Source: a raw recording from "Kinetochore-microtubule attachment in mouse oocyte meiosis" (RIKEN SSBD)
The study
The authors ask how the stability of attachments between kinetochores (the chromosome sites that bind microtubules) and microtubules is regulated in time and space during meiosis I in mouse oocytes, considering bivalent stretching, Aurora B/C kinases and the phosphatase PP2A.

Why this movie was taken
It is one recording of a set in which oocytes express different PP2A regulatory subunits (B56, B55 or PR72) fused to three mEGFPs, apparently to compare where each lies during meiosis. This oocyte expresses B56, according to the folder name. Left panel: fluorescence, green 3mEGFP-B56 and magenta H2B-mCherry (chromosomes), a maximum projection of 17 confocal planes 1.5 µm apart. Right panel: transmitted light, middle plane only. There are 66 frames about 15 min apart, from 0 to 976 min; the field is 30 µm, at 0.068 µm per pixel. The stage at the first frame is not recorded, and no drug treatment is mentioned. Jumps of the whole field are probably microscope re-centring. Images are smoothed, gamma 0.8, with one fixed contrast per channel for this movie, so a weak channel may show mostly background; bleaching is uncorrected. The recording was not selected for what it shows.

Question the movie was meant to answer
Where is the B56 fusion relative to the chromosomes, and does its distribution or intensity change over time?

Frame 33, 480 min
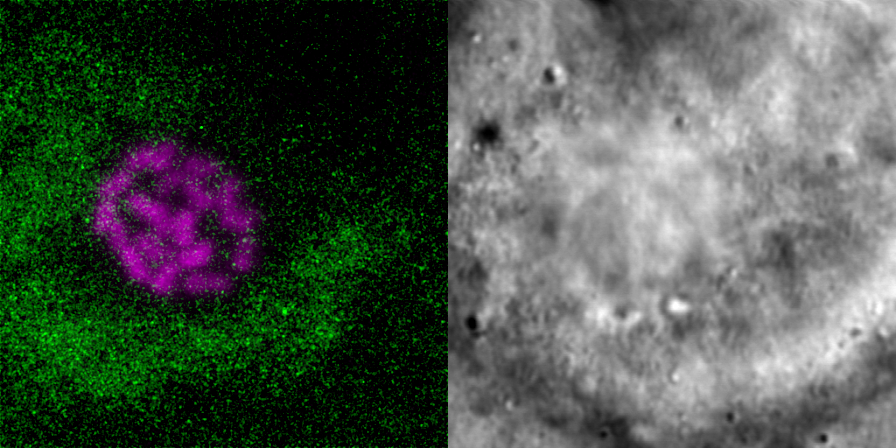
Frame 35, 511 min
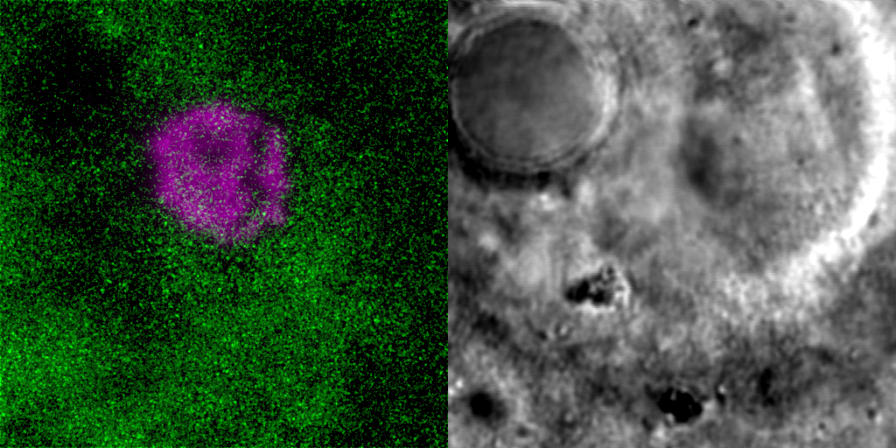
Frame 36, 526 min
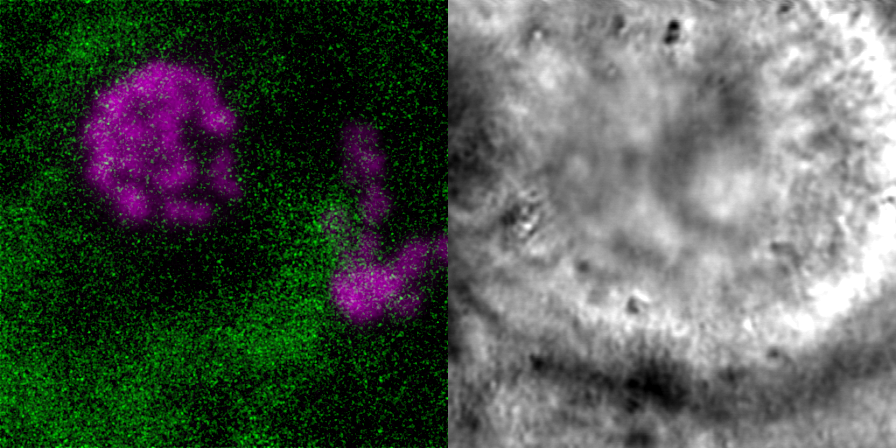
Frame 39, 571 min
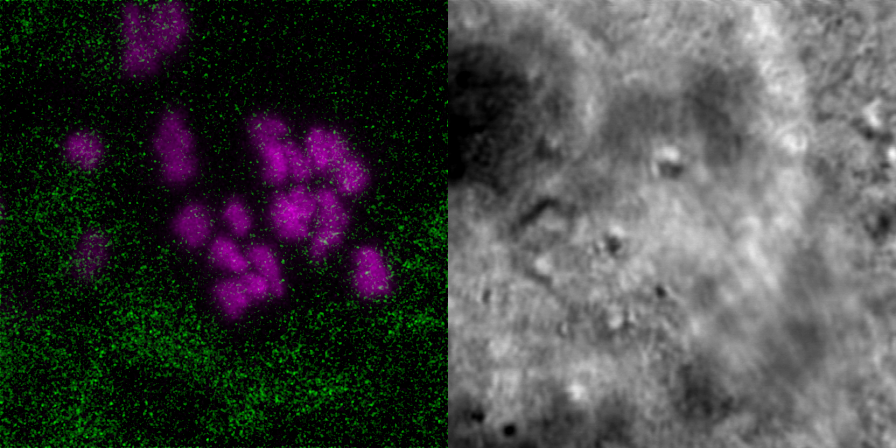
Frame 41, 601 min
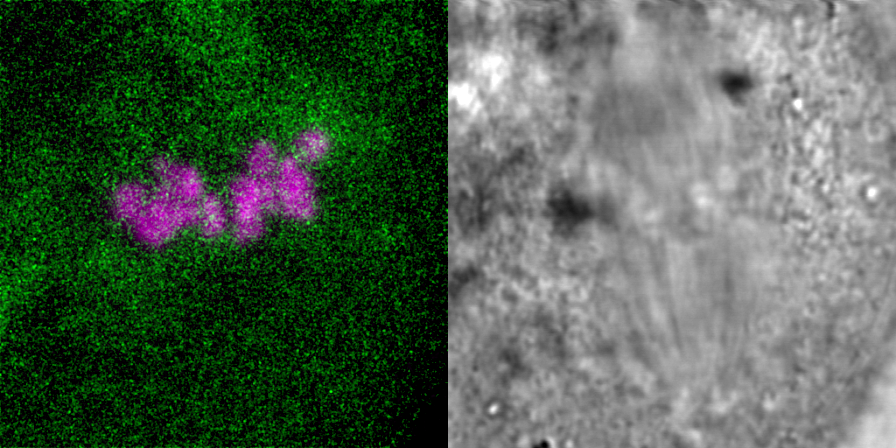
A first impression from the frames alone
The two chromatin sets may have come back together before the second spindle formed. Frames: two groups are distinct at 526 min. At 556 min an armed cluster lies next to a scattered set, at 571 min outlying bodies and another cluster lie near it, and by 586 min nearly everything in view is one plate with one stray body. No polar body or cleavage boundary is identified. Inference: cytokinesis may have failed, allowing both sets to share one spindle and make a diploid metaphase II. The armed cluster could equally have left in a polar body outside the field.

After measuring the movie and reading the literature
No sign that the chromosome sets rejoined
In one mouse egg two chromosome groups briefly share the view after the first division and a single plate follows; nothing shows the groups joining, the plate is not as wide as a normally spaced double set should be, but a tightly packed double set cannot be ruled out.

Whether the two chromosome sets of this one oocyte reunited cannot be tested directly. That needs total H2B in three dimensions or a chromosome count, and only maximum projections exist, with the final plate edge-on throughout.

What is seen: at 526 min a round set and an armed cluster are apart. At 556 min the view holds more than one set, 126 µm² of H2B area against 80 in the previous frame and about 56-79 in scattered single sets of siblings. At 571 min chromatin lies at the border, and at 586 min there is one plate and a stray body. No frame shows one group entering the other, and registration between frames fails.

How wide would a merged plate be? Edge-on models built from five real pole-on sibling plates give 12.5-13.1 µm for one set and 18.3-18.7 µm for two sets at normal spacing. The measured median is 14.0 µm, so merger at normal spacing is disfavoured. Two sets squeezed into the usual width would measure 12.9-13.4 µm and are not excluded. Plate area does not help: at similar thickness the models give 44-48 µm² for one set and 50-52 µm² for a squeezed double set, with SD about 5-6, and the measured 53 µm² is nearer the second. The ratio to metaphase I, 0.63 against 0.59-0.73 in five siblings, is weak because viewing angles differ. In its first six frames the plate averages 15.3 µm long, the top of the sibling range. These points go against my reading.

Siblings give the expected course. In 5 of 5 opened a second group appears at or after anaphase, in 2 of 5 it lies in a separate outlined cell, and in 0 of 5 do the sets merge. Here metaphase I was pole-on, so the sets separate in depth and overlap in projection. A round outline in frames 32 and 35-36 could be a polar body bulging end-on, or the egg's cortex; no septum is visible. Between 571 and 586 min the transmitted view changes from dome to granular cytoplasm with a spindle, so re-centring or a switch of followed set could create the apparent reunion. This mechanism is inferred.

I put ordinary division at about 80%, full merger at 12% and partial exchange at 8%. Two observations would favour failed cytokinesis, the lack of a green midbody and of any later second set, but both could lie outside the imaged volume. The record is silent and the source paper, Yoshida et al. 2015 (identified), was unavailable. The nearest opened paper, PMC6680117, describes normal segregation in live mouse oocytes; nothing new is established beyond it.

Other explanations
1. Full merger after failed cytokinesis (about 12%). Seen: excess chromatin in frame 38, then one plate 30 min later, and an area slightly above the one-set model. Against: length excludes normal spacing in the model; 0 of 5 siblings merge. A plate packed twice as tightly is not excluded. No true merged case was available as a positive control.
2. Switch of the followed set: frames 33-39 polar-body set, frame 40 onward egg set. A variant inside the 80%. For: scatter becomes a plate on a large spindle in one 15 min step; in frame 38 part of the armed group overlies the green rim while the scattered set lies in a dark area. Which set belongs to which cell is undetermined.
3. Partial exchange, a few chromosomes returned or lost (about 8%): untestable, as the plate cannot be counted.

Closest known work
Nearest opened: PMC6680117 (passages), live H2B-mCherry imaging from anaphase I to metaphase II in mouse oocytes, a secondary oocyte with 20 dyads and a deteriorating polar body. Same marker and stage; differs in having centromeres labelled and 3D analysis. Nothing is left as established new, because the present movie is compatible with this course.
PMC3878103 (passages): MKlp2 inhibitor blocks polar body extrusion, oocytes held at metaphase I or telophase I; passages read report no merged metaphase II plate.
PMC10979585 (passages): KIFC3 antibody lowers polar body extrusion; no merger in passages read.
PMC3849472 (not opened, search abstract): porcine polar-body chromosomes injected into enucleated eggs can complete meiosis II; a manipulation, not a reunion.
PMC3128265 (not opened, search abstract): Spire and Formin-2 in asymmetric division.

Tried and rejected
Raw summed H2B: brightness varies with depth and expression, so measures were normalised to each frame's peak. Area as proof of one set: rejected, because the models in checks show it barely separates one set from a squeezed double set; both models use assumed dyad shape and depth blur. Counting maxima in the plate: fails (8-19). Registration: fails. Midbody: a compact bright green body is seen after anaphase in B56 siblings (strong in L14 and L15) and not here, which would by itself favour failed cytokinesis; but green is scaled per movie and the body may lie outside the volume, so it was given little weight. No second chromatin group shows in the high-gain frames sampled from 40 to 66; it may be outside the 30 µm field. Edge-on sibling control: selected narrow frames have areas of 48-66 µm² in L23 and 55-59 in B55 L16, with widths 6.5-8.4 µm, so none is as thin as the present plate.

